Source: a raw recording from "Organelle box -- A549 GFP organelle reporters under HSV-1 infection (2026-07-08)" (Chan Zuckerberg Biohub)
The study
Live human lung adenocarcinoma cells (A549), each well carrying one GFP organelle marker, are left uninfected or infected with mCherry-tagged herpes simplex virus 1 (HSV-1) at MOI 3 and imaged on a spinning-disk confocal every 3 h.

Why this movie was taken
It is one uninfected control field of 14 for this marker (wells A5, D5), for comparison with 21 infected fields (wells B5, C5). It was not chosen for what it shows and may be uneventful. Four panels show the same field. Top left: GFP-tagged ATP1B3, a plasma membrane marker, as a maximum projection that may not span the cells' whole depth. Top right: label-free phase, one plane. Bottom left: the virus's mCherry channel, one plane. Bottom right: Hoechst (DNA), one plane. Seven frames, at 0, 3, 6, 9, 12, 15 and 18 h after virus was added to the infected wells; 0.351 µm per pixel. Fluorescence is shown with gamma 0.7 and fixed contrast, and the brightest parts can saturate. Bleaching, drift and focus are uncorrected. Cells can move, divide or detach unseen between frames. Fields of one well may overlap and are not independent replicates.

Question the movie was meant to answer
Without virus, what do the cells, their ATP1B3 signal and their nuclei look like over 18 h, and does anything change?

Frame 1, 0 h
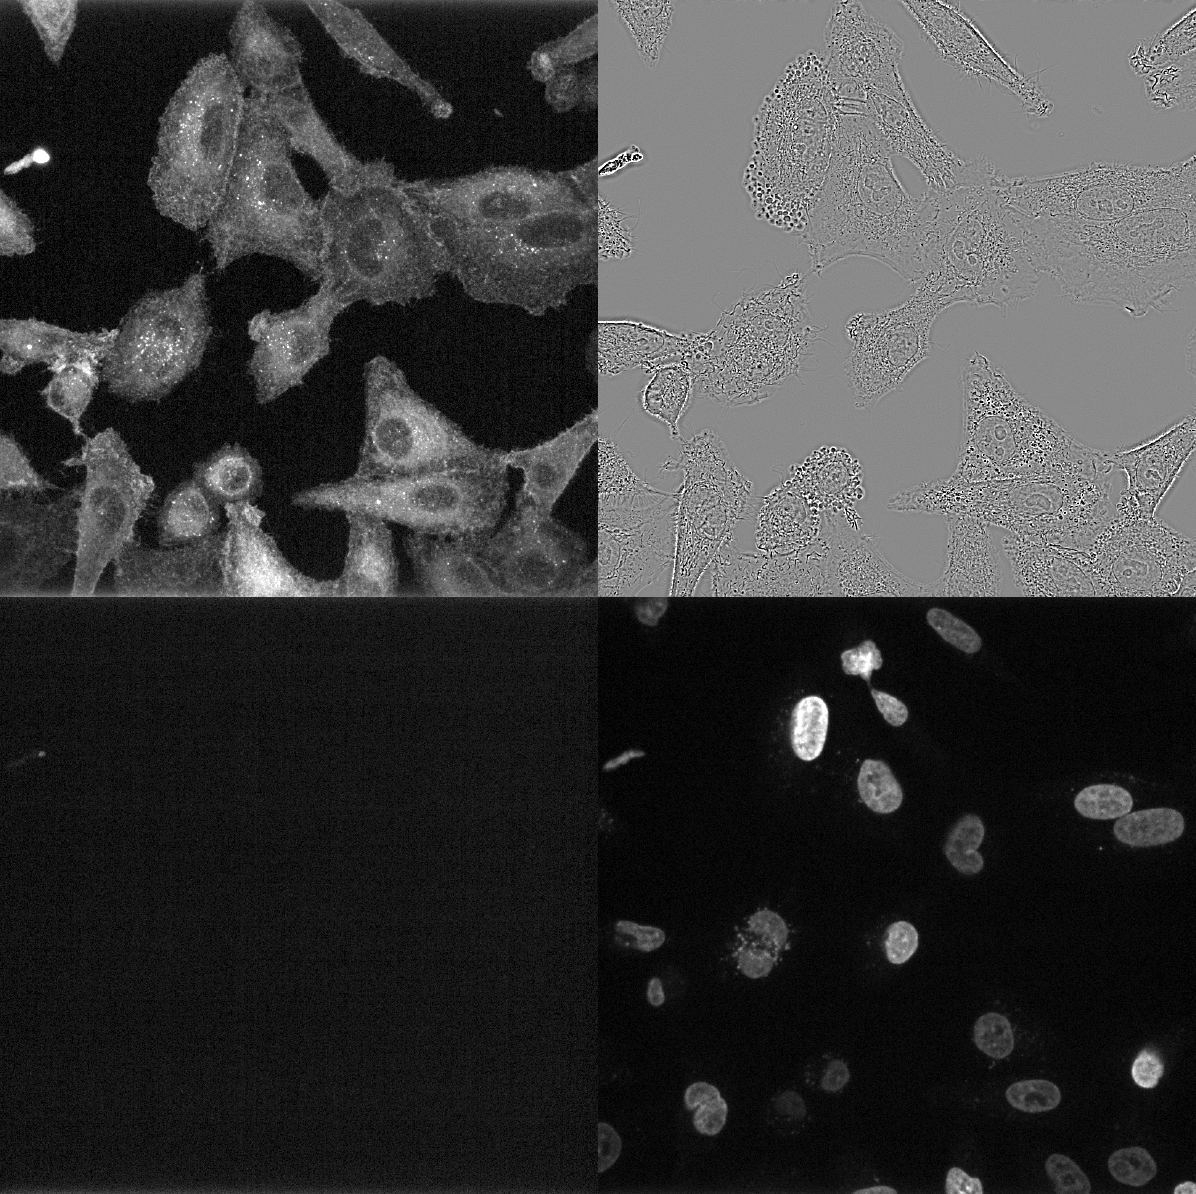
These A549 cells are an alveolar-type lung cancer line growing as a sparse, flattened sheet, and they carry GFP on ATP1B3, the β3 subunit of the Na⁺/K⁺-ATPase. In other work, β subunits help the catalytic α subunit fold and leave the ER, and the assembled pump then maintains ion gradients at the plasma membrane. HSV-1 takes over transcription, membrane traffic and nuclear organisation, so this uninfected field shows how much those features drift on their own.

ATP1B3 covers the spread cell surfaces and picks out spiky margins and some contacts between neighbours, while nuclei stay darker. Perinuclear puncta are probably endosomes, lysosomes or Golgi carriers, and the nuclear rim in some cells suggests an ER pool of newly made protein. Expression varies from cell to cell.

Most nuclei are oval with interphase texture, and I see no clear mitotic figure. Several are lobed or paired, and one irregular nucleus is joined to a teardrop-shaped one by a thin DNA strand, probably a chromatin bridge left by faulty division. Some cells are packed with round vesicles, perhaps lipid droplets or vacuoles. The viral channel is empty except for a shrivelled fragment that also shines with GFP and Hoechst, so it is probably autofluorescent or dye-laden cell remains.

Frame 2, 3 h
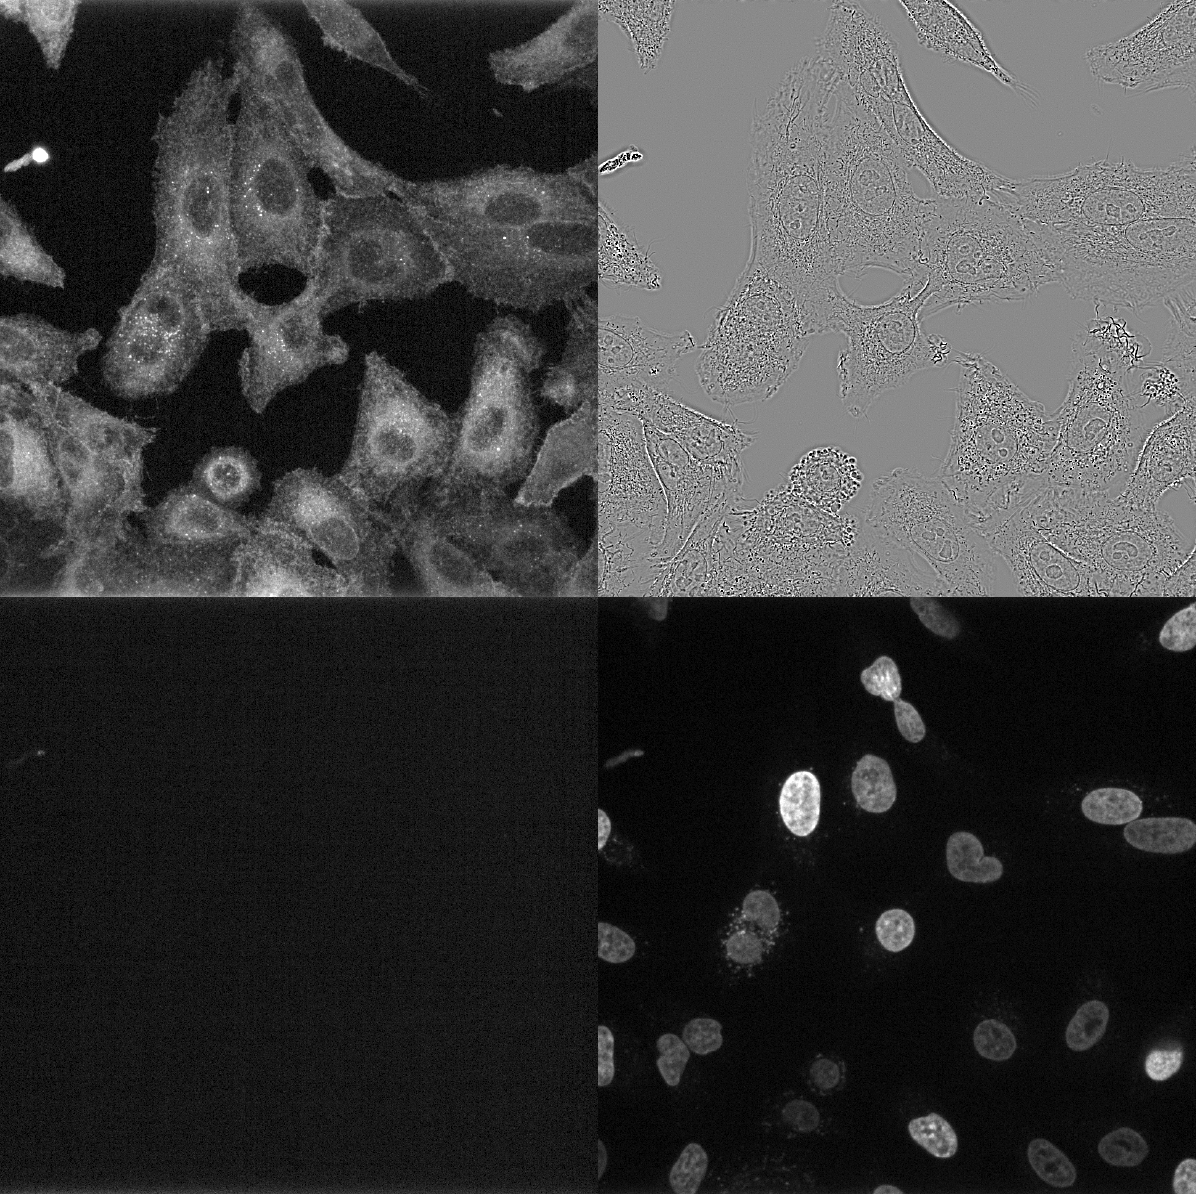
Without virus, these cells are crawling, spreading and remaking contacts. The oval, vesicle-rich cell with the brightest Hoechst signal has flattened into a long sheet, its nucleus shifting about 27 µm, probably through actin-driven protrusion and new adhesions. Its crowded round bodies have largely gone, which argues against stable lipid droplets; surface blebs or transient vacuoles now fit better. The small round cell lower in the field still carries its own.

This cell and its neighbours now join the binucleate cell and another below, enclosing a cell-free gap. ATP1B3 lines some of these contacts, where two membranes lie side by side. Its bright perinuclear puncta persist but are only about half as dense per cell area as at 0 h, while its overall level in cells is down by only 5–7%. An internal vesicle pool is probably dispersing as the cells spread, though a small focus change could hide some puncta.

The bridged nuclei remain joined by a shorter neck, and the kidney-shaped nucleus is still indented, so odd nuclear shapes persist without infection. No mitotic figure is caught, and the viral channel still holds only the dead fragment.

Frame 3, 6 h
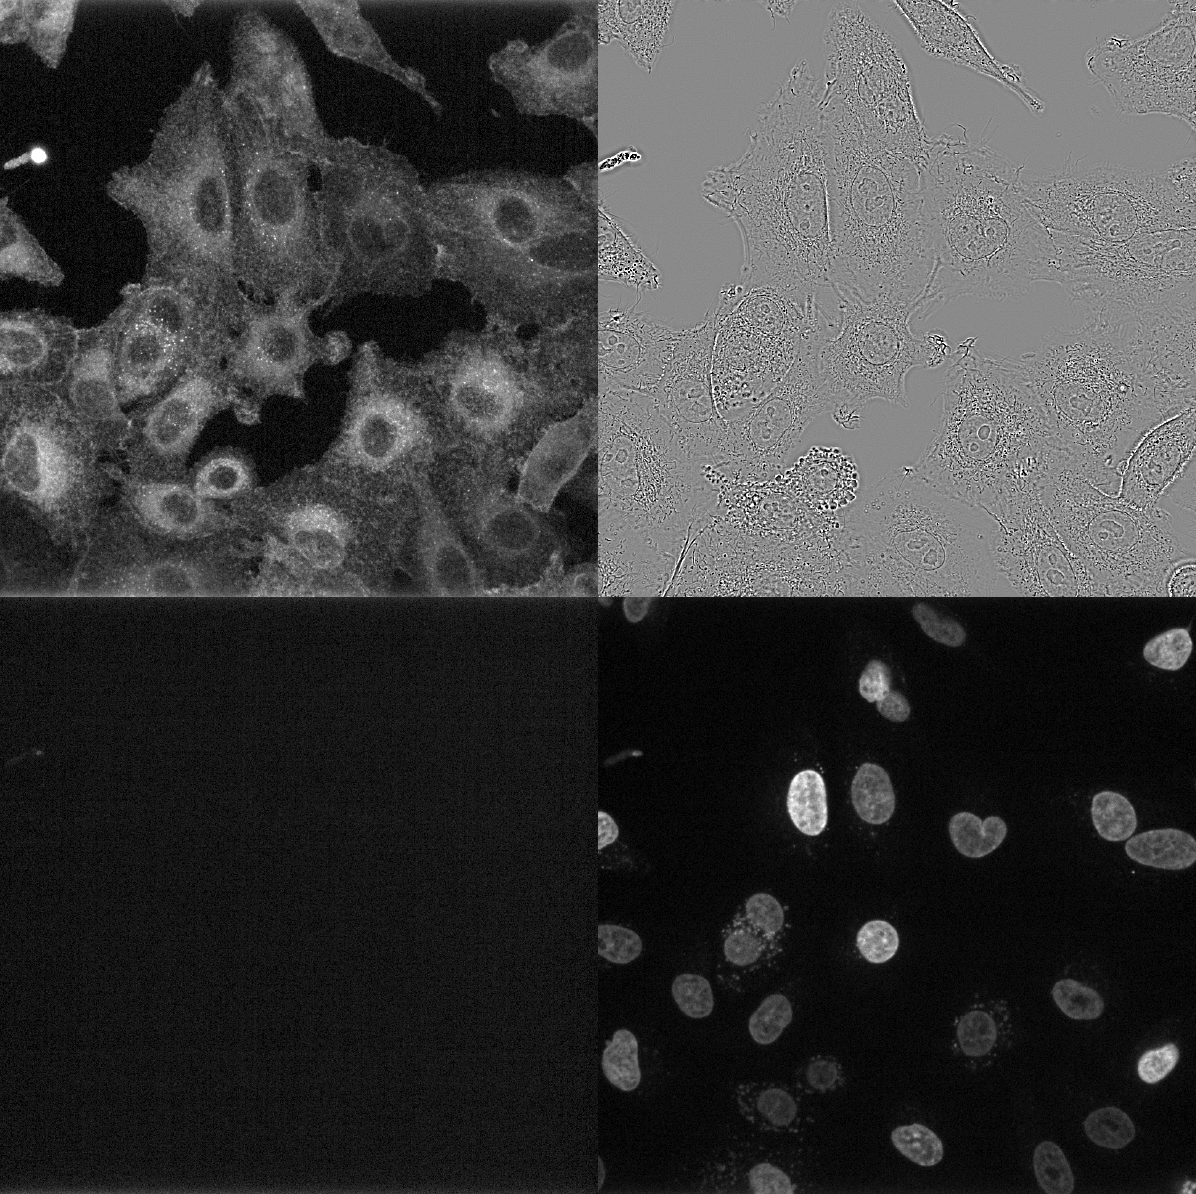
The uninfected cells keep spreading and crawling, and the sheet is closing up. The gap enclosed at 3 h has shrunk to small slits as the cells around it advanced. Two neighbours whose nuclei lay side by side have probably moved apart, each by about 25 µm, into open space beside the binucleate cell, so that earlier pairing need not mean a shared cytoplasm.

On the right, blebby cell ends have given way to broad, thin margins, consistent with actin-driven spreading. ATP1B3 follows these shapes: it falls by about a quarter over the flattened cell with the indented nucleus, and the typical signal beside a nucleus is now about 1.45 times that farther out, against 1.2 at 3 h, probably because spread cells are thickest, or hold most ER and Golgi protein, around the nucleus. Bright puncta are still sparser than at 0 h, although the binucleate cell keeps its own; Hoechst specks nearby suggest lysosomes taking up dye.

The bridged nuclei now overlap, hiding any strand, and their cell has withdrawn its long tail. A rounded cell at the field edge could be entering mitosis but is cut off. The viral channel is unchanged.

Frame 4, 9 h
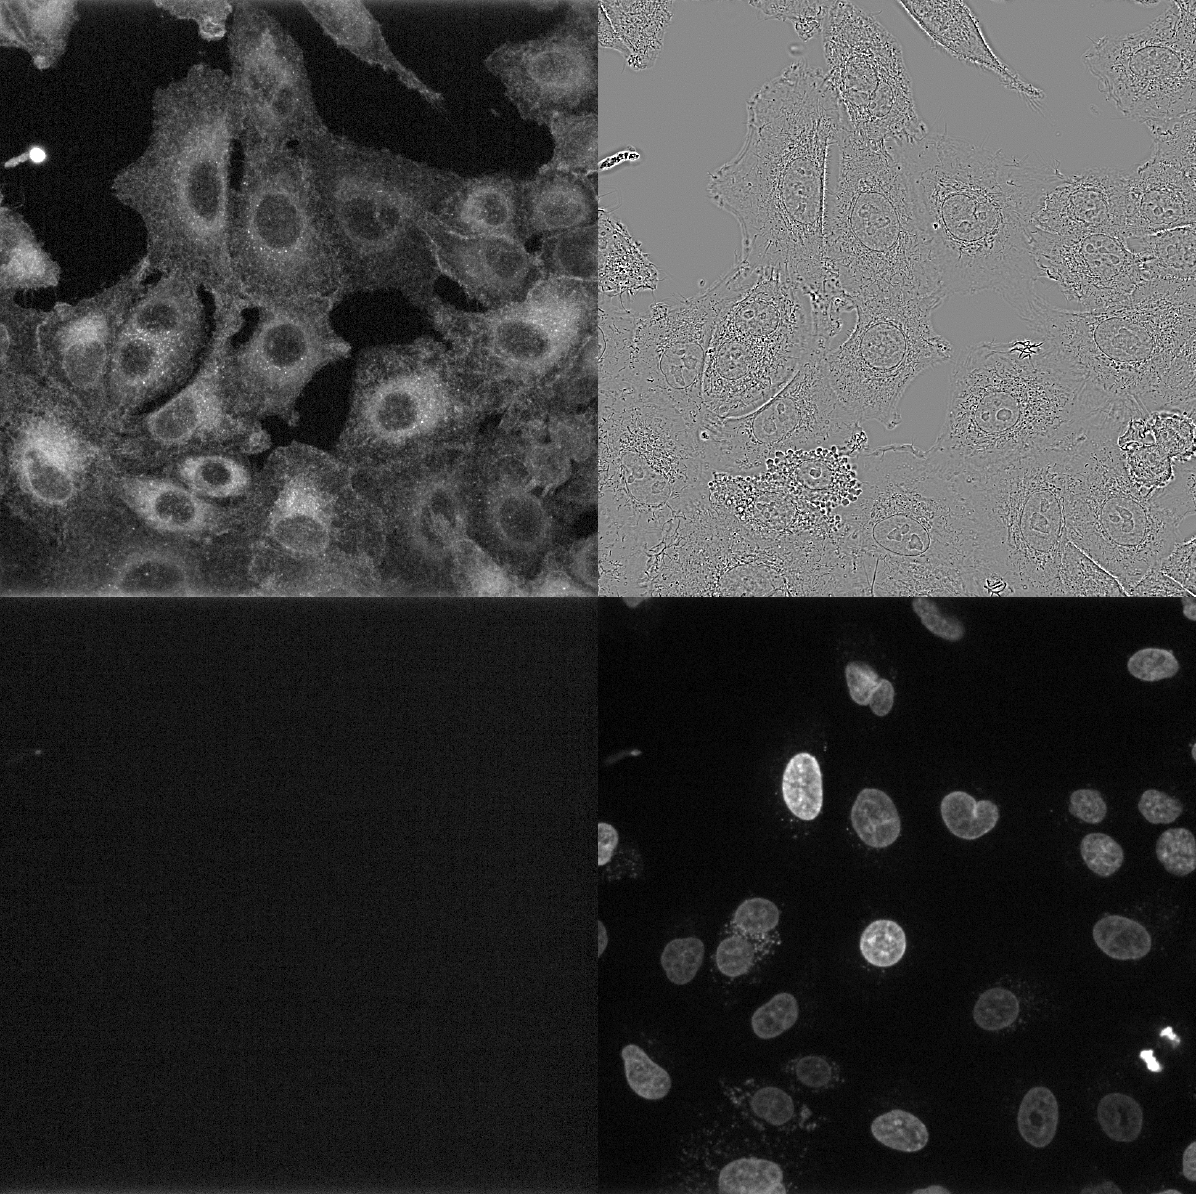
The uninfected cells are dividing: at the right of the field, two neighbouring interphase nuclei at 6 h have become a group of four smaller ones, each with mottled chromatin. Two divisions within 3 h fit best, with daughters now back in interphase, although cells arriving from outside the field could account for some. ATP1B3 picks out thin borders between these compact cells, suggesting that plasma membrane pumps line their contacts.

Below them, the narrow cell with a bright, compact nucleus has been caught in what is probably telophase. Its DNA is now two small, intensely condensed masses about 11 µm apart, and the cell has rounded and pinched into two rough, blebby lobes, each holding one mass. Such cleavage fits cytokinesis better than apoptotic fragmentation, and in other dividing cells cortical blebbing is common at this stage, but one frame cannot exclude death.

Elsewhere, advancing margins narrow the large gap while a slit opens beside the binucleate cell, so contacts also break. The small vesicle-rich cell has flattened yet keeps its round bodies, weakening the bleb explanation there. The indented and bridged nuclei persist, and the viral channel is unchanged.

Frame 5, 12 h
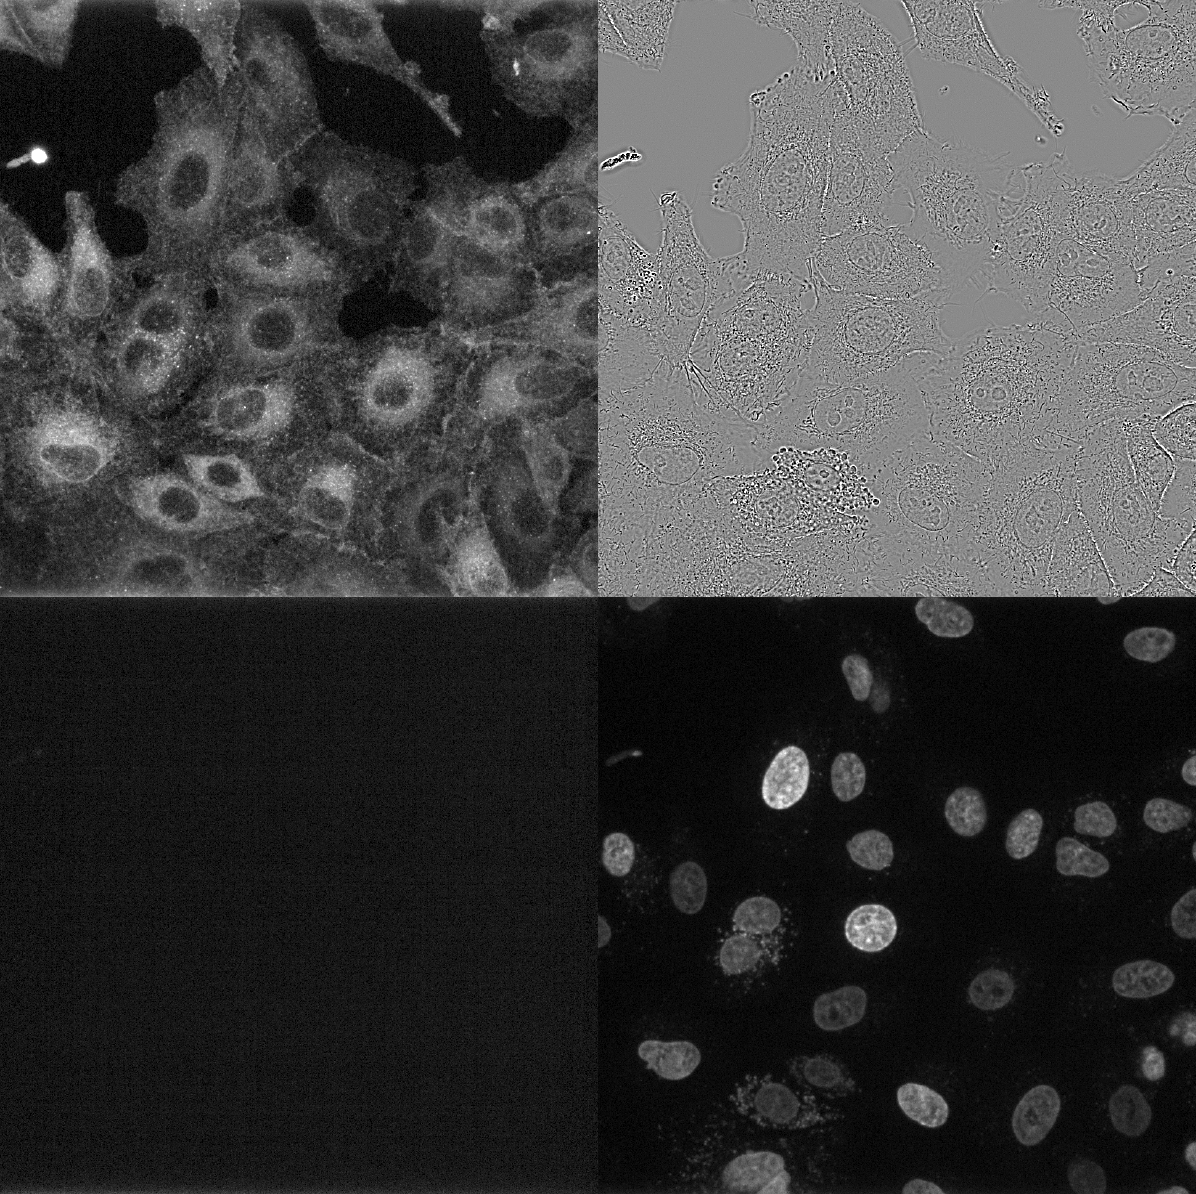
The uninfected cells are proliferating. Two large nuclei, the creased one beside the brightest Hoechst nucleus and its indented neighbour, have each been replaced by two smaller, smooth interphase nuclei about 22–27 µm apart. Mitosis within the 3 h gap fits best, though neither mother was caught dividing; rebuilding the nuclear envelope around separated chromosomes would also explain why the indentation is gone.

The two condensed masses from 9 h now appear as small nuclei with looser chromatin in narrow, smoother-edged cells. That confirms late mitosis as the better reading, since apoptotic fragments would not be expected to decondense.

Cells also keep crawling: the one left of the binucleate cell has shifted about 25 µm and drawn out a blunt process, while advancing neighbours shrink the gaps. ATP1B3 still marks margins, contacts and perinuclear puncta without an obvious overall change since 9 h. The vesicle-rich pair keeps its round bodies and Hoechst specks, and the viral channel shows no infection signal.

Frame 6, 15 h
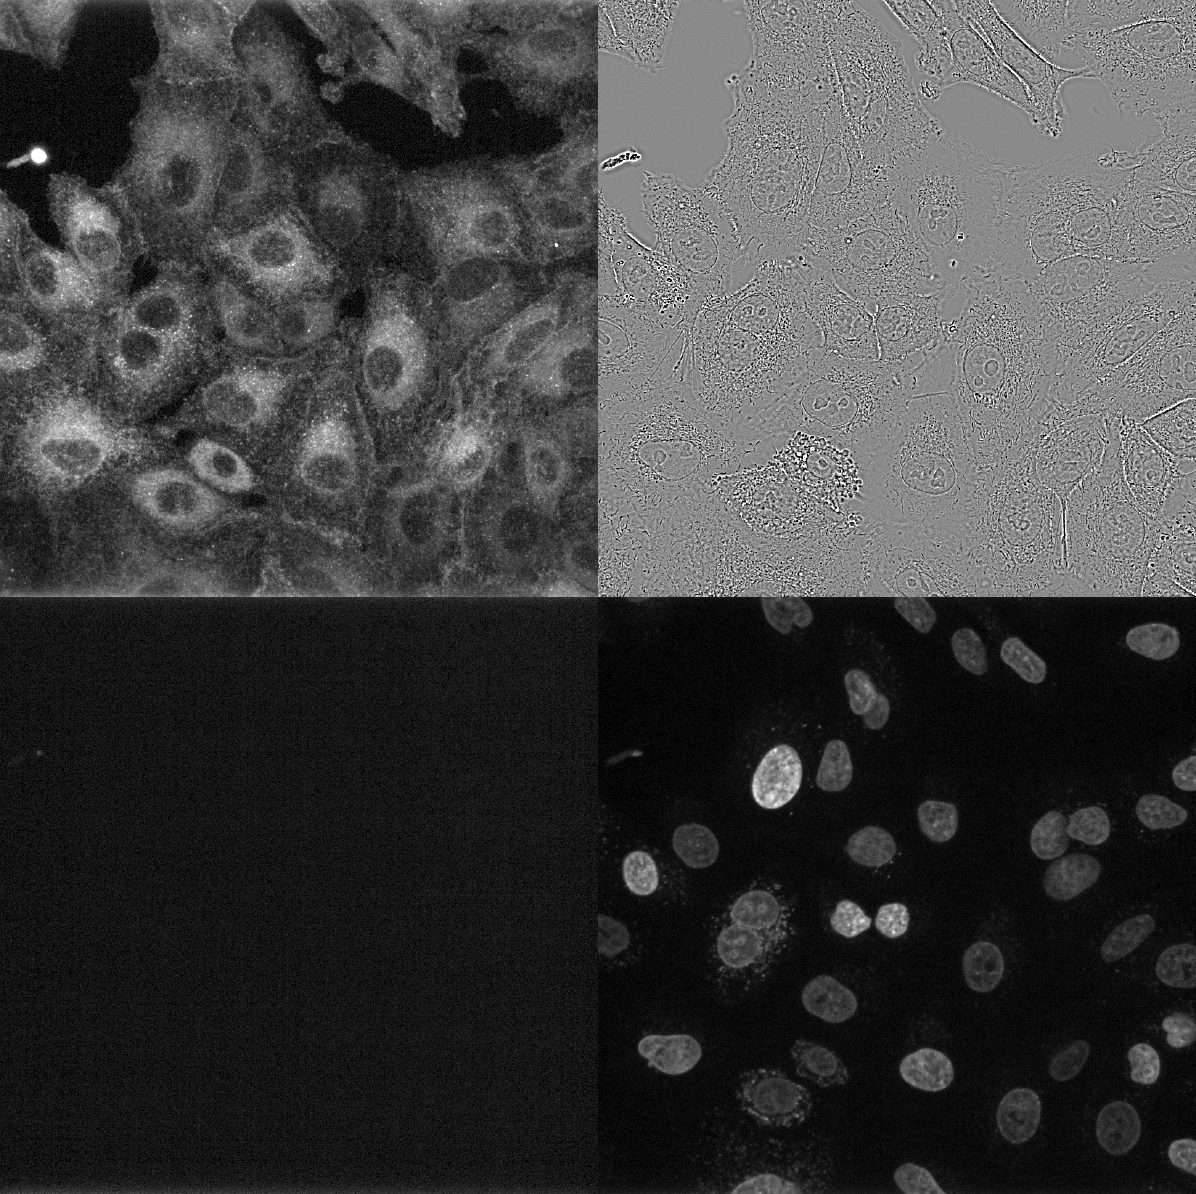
The uninfected sheet is still proliferating. Near the centre, the large round nucleus that was bright and coarse-textured at 12 h is replaced by two small, bright nuclei about 15 µm apart. Phase shows a new boundary between the daughter cells, so the mother probably completed mitosis within the interval. The mother's summed Hoechst signal had roughly doubled between 0 and 12 h while its nucleus grew, and each daughter now carries about 40% of it, as expected for a genome replicated in S phase and then shared, although a single optical plane cannot give true DNA content. The clumpy chromatin suggests early G1.

Migration continues too. The cell beside the large gap has stretched into it, its nucleus becoming oval, and almost closed the opening. Lower right, a bright ATP1B3 cell has probably crawled about 40 µm inward, with a straight tail-like line behind it. The cell left of the binucleate one has absorbed its blunt process as its nucleus advanced. Extra elongated cells at the top may be arrivals or daughters.

ATP1B3 is brighter around some nuclei, but the field-wide contrast between perinuclear and outer cytoplasm has not risen. The vesicle-rich pair persists, and the viral channel shows no infection.

